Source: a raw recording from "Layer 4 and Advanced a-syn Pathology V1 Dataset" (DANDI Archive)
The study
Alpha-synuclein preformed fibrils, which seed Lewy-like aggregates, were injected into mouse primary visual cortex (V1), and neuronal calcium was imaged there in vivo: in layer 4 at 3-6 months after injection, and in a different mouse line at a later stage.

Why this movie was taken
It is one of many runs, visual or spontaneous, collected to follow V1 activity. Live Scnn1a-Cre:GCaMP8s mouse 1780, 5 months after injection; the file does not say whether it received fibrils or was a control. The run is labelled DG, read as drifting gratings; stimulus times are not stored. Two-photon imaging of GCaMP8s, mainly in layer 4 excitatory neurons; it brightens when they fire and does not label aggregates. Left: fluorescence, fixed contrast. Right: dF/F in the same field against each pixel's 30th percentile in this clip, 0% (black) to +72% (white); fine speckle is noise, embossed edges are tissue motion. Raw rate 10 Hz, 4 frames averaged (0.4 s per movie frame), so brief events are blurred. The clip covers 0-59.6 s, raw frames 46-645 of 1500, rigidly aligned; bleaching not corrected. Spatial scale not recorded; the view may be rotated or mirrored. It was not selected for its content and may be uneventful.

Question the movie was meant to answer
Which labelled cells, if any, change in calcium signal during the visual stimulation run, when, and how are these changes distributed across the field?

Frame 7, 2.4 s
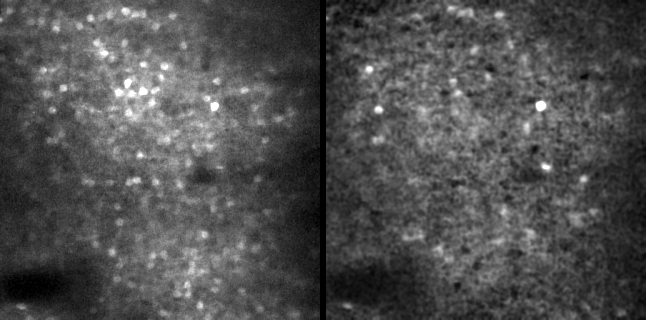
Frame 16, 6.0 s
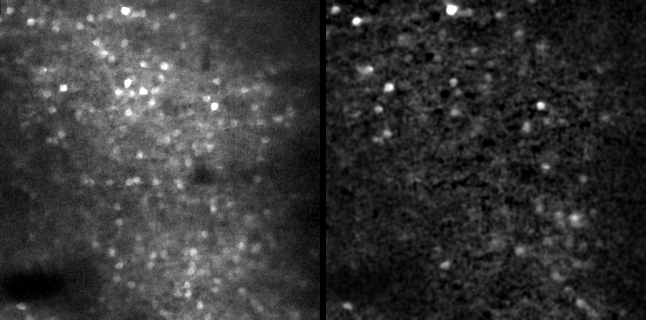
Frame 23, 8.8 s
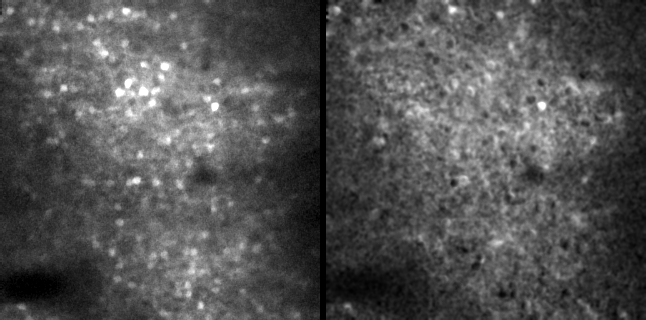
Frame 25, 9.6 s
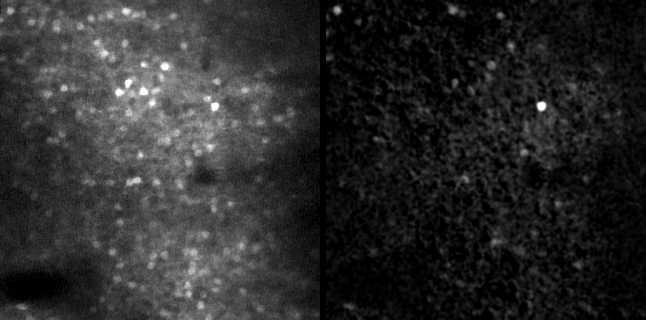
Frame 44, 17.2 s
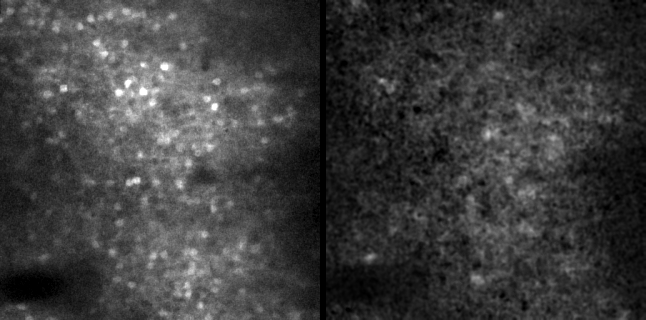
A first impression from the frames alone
A hidden cadence of about 8 s: shared-signal troughs recur near 2, 10, 18, 26, 34, 42, 50 and 58 s, several ending in a one-frame jump. The notes treat the neuropil rises as irregular, but the troughs line up. Seen in the frames or measured in the notes: lows near 1.6, 10.0-10.8, 18.0-18.4, 26.0, 33.6-34.0, 42.0, 49.2-49.6 and 57.6 s, so successive spacings are close to 8 s. The later ones are followed by abrupt recovery at 26.4, 34.4, 42.4-42.8, 50.0 and 58.0 s. Broader rises often fall between troughs (5-7, 21.6, 30.4, 39.2, 54.8 s). Inference: this could be the unrecorded grating trial clock, which would let responses be assigned after all. Other causes are a slow arousal or vascular rhythm, or light from the stimulus display reaching the detector. Display light would explain why the shadow changes by a similar percentage and why cell contrast fell less than diffuse signal near 34 s. The pattern was found after the fact: returns after 10 and 18 s are gradual, some lows are broad, and there are extra dips.

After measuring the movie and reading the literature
Background glow may follow a four-second grating beat
The 8-second dips seen in this recording are not a reliable clock, but two of three other recordings labelled as visual stimulation, and this one more weakly, carry a roughly 4-second beat that two spontaneous recordings lack, which is probably the visual cortex responding to the unrecorded stimuli.

No stimulus log and no full-length 10 Hz recording were available, so the cause of this rhythm is untested. What can be judged is timing.

Between labelled layer 4 cells lies a haze of fluorescence from dendrites, axons and out-of-focus cells. The first reader saw it dip about every 8 s and often recover abruptly. Those dips exist and are not repeated frames or lateral movement. But 8 s fails as a clock: a free search for evenly spaced troughs gives p=0.007-0.022, yet there is no 8 s spectral line (p=0.54), no odd/even alternation, no repeat in three other grating movies, and a similar 7.4 s spacing in the same animal's spontaneous run, weaker under the stricter surrogate (p=0.15).

What repeats is half that interval, in 3 of 4 grating-labelled movies and 0 of 2 spontaneous ones. Mouse 1965 rises every 3.96 s; mouse 1151 every 3.98 s; this movie has a weak 3.90 s peak that counts only because 4 s was tested specifically (p=0.04; 0.46 for any period). Cells tell the same graded story: 146 of 211 regions carry the beat in 1965, 17 of 190 in 1151, 20 of 205 here, 4 of 172 in this mouse's second grating run, and none of 326 in the spontaneous movies.

Several results count against reading this clip as a clean stimulus record. Its phase shifts by 1.1 s between halves, while 1965 and 1151 stay steady. Removing the global haze leaves 10 of 205 regions and no significance at a freely chosen period. The same mouse's other grating run fails. Agreement of phase across movies leans on 1965 (p=0.033; 0.087 without it). Thresholded onsets show no lock.

The best explanation is a visually evoked layer 4 neuropil response about every 4 s: strong in 1965, likely in 1151, about even odds here, mixed with spontaneous swings. Display light is not the main source, because the 4 s component scales with local brightness (r=0.77 here), but an additive share near a fifth is allowed.

Processing matters. The excerpt holds only 15 cycles, and averaging four raw frames blurs onsets and could alias heartbeat, display refresh or grating frequency. Contrast clipping ruins the shadow trace. Averaging would not by itself make a 4 s beat confined to grating runs.

Grating-driven V1 neuropil is known (PMC5519560), as are layer 4 Scnn1a neuropil responses to phase-reversing gratings (PMC6971207). What remains is a candidate 4 s trial period and an unexplained 0.3-0.7 s timing gradient across the field.

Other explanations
1. True 8 s trial clock: about 5%. Against: no 8 s line in any of 4 DG movies, no odd/even difference, a jump at 38 s between lattice points.
2. Spontaneous/arousal or vascular fluctuation as the whole cause in this clip: about 35%. For: 7.4 s lattice in the same mouse's spontaneous run, 1.1 s phase shift between halves, failure in the second 1780 DG run. Against: ROI power peaks at 3.94 s (any-period p=0.015). It does not explain 1965 or 1151.
3. Display light at the detector: about 7% as the main cause, but a minority share is not excluded. The 4 s component itself scales with local brightness (r=0.77 main, 0.92 in 1965, 0.80 in 1151), yet has a positive zero-brightness intercept of 0.19 (main), 0.22 (1965) and 0.43 (weak run) of mean gain, -0.03 in 1151. So roughly a fifth could be additive light, out-of-focus signal or dark-level error (with the dark level 10 counts lower: 0.10, 0.20, 0.39, -0.12).
4. Laser-power or detector-gain fluctuation: about 3%. Fits proportional gain, not DG-only timing or reproducible lag maps.
5. Motion or focus: lateral motion has no 4 s power (1.9 in main). Sharpness has 4 s power 11.3 in 1965 (0.7 in main); it falls as dF rises (r=-0.87), which a brighter haze would cause, but stimulus-linked axial motion is not excluded.
6. Aliasing of heartbeat, display refresh or grating temporal frequency by 0.4 s sampling: about 5%, untestable without the 10 Hz data; the same alias would have to fall at 4 s in different mice.

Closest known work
PMC5519560 (opened), the nearest: layer 2/3 V1 neuropil responds to drifting gratings more reliably than nearby somata and has a spatially coherent component. Same: diffuse, field-wide grating-related signal. Differs: known stimulus times, OGB/GCaMP6s, about 2 s cycle, no fibrils.
PMC6971207 (opened): Scnn1a-Cre layer 4 GCaMP6f endoscopy; presumptive layer 4 neuropil responds to phase-reversing gratings. Differs: one-photon, familiarity study.
PMC8643497 (opened): 10 Hz two-photon imaging of S1 after fibril seeding; neuropil subtracted; passages returned contained no gratings.
PMC4299654 (abstract only): stimulus-triggered two-photon analysis toolbox.
Left as new: only a candidate ~4 s trial period for these unlabelled runs, and an unexplained timing gradient across the field.

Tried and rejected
- Using the main movie's 8 s phase to predict jumps in other DG clips: no consistent match.
- Harmonic power at 8 s: significant only in 1965, where it is its 4 s harmonic.
- Thresholded ROI onset counts at 4 s: not significant in any movie (main p=0.217, 1151 p=0.077); 93-224 events per movie.
- Trial similarity to find a repeating direction order: nothing.
- Odd/even reproducibility of 4 s response maps: only 1965 (r=0.88); main 0.27, 1151 -0.13, second 1780 run -0.01.
- Global-neuropil regression: removes main's any-period significance.
- Motion check failed on a library argument, rerun in a check.
- Not possible here: stimulus log, 150 s at 10 Hz, non-tissue pixels, laser-off control.

